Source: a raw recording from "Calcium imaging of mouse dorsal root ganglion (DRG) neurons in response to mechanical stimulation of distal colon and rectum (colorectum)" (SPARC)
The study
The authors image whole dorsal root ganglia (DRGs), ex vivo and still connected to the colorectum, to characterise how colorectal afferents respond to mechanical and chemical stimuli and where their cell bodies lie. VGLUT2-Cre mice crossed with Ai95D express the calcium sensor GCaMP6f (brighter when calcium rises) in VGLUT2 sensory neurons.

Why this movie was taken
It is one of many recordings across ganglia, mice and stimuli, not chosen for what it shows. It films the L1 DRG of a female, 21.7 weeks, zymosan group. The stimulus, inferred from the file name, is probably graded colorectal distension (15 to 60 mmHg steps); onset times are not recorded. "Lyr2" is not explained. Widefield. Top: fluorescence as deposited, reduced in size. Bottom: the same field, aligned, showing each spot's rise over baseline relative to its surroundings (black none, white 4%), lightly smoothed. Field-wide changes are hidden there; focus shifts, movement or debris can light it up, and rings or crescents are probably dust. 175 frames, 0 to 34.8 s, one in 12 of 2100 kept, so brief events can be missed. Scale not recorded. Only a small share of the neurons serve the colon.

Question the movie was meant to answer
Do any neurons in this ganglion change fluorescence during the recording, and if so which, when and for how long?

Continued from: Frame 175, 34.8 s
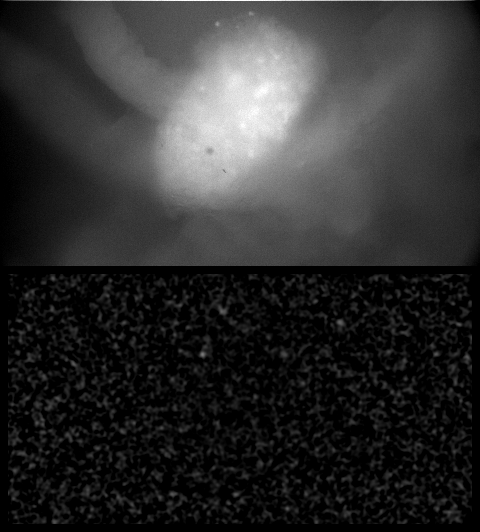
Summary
The L1 ganglion holds sensory-neuron cell bodies. Spikes arriving from peripheral axons are known to open calcium channels in the soma, brightening GCaMP6f until pumps and buffers clear the calcium. Here most of the ganglion stayed quiet while a few somata changed, mostly out of step. A compact mid-ganglion soma was raised from 0.0 s and declined stepwise to baseline by about 15 s. A broader neuron beside it rose within 0.4 s at 5.4 s, had largely recovered by 7.6 s, gave small transients near 10.2 and 11.4 s, and was active again at 22.8 to 24.6 s and 25.4 to about 31 s. A lower-end neuron responded near 5.8 and 8.2 s, then gave the clearest transient: up from 27.2 s, almost 8% at 28.4 s, half recovered by 29.2 s and near baseline by about 31.4 s. A compact spot beside a dark speck rose at 1.2 to 2.0 s. A lower-flank signal came and went between 10 and 22 s. An upper-margin neuron was raised from 29.6 s to the end, peaking at 32.4 s. The whole ganglion was slightly displaced from 25.6 to 30.4 s, possibly by a distension step. Focus was otherwise steady.

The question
Partly answered. Two neurons very probably change fluorescence: the lower-end cell (5.8, 8.2 and 27.2 to about 31.4 s) and the broader mid-ganglion cell (5.4 to 7.6 s, briefly near 10 and 11 s, 22.8 to 24.6 s, 25.4 to about 31 s). Both also flicker in three other recordings of this ganglion. The compact mid-ganglion soma (0 to 15 s), the spot beside the speck (about 1.2 to 7 s), the lower-flank cell (10 to 22 s) and the upper-margin cell (29.6 to 34.8 s) are probable. The other compact spots over bright somata are uncertain because slight local movement can imitate them. The displacement at 25.6 to 30.4 s is the only candidate stimulus mark. Without a pressure record or colonic labelling, the movie cannot show whether any cell responds to distension or serves the colon.

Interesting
1. The ganglion jumped and sprang back 4.8 s later in both distension recordings, but in neither shear-flow recording. Similar experiments used 5-s pressure steps [PMC6513768], so the colorectum may tug the ganglion at a strong step. The mid-ganglion neuron began to rise with the jump in both, though it also fires without one. Moderately sure that the jump is stimulus-linked, unsure of the neural response. Test: log pressure and repeat the steps many times.

2. The lower-end neuron fired at least three times here and also in both shear-flow recordings, and in the other distension recording it stayed nearly silent during the jump. This favours ongoing firing, which calcium imaging has shown in DRG neurons in an inflammatory pain model [PMC11017743]. Moderately sure. Test: record without stimuli, block spikes in the nerve, and compare zymosan with saline animals.

3. The mid-ganglion and lower-end neurons rose within about 0.4 s of each other near 5.6 s. Colonic inflammation increases gap-junction coupling among satellite glia in mouse DRGs [PMC4602093], but coupling is only a guess: each cell later fired without the other, so coincidence is likelier. Test: longer recordings with gap-junction blockers.

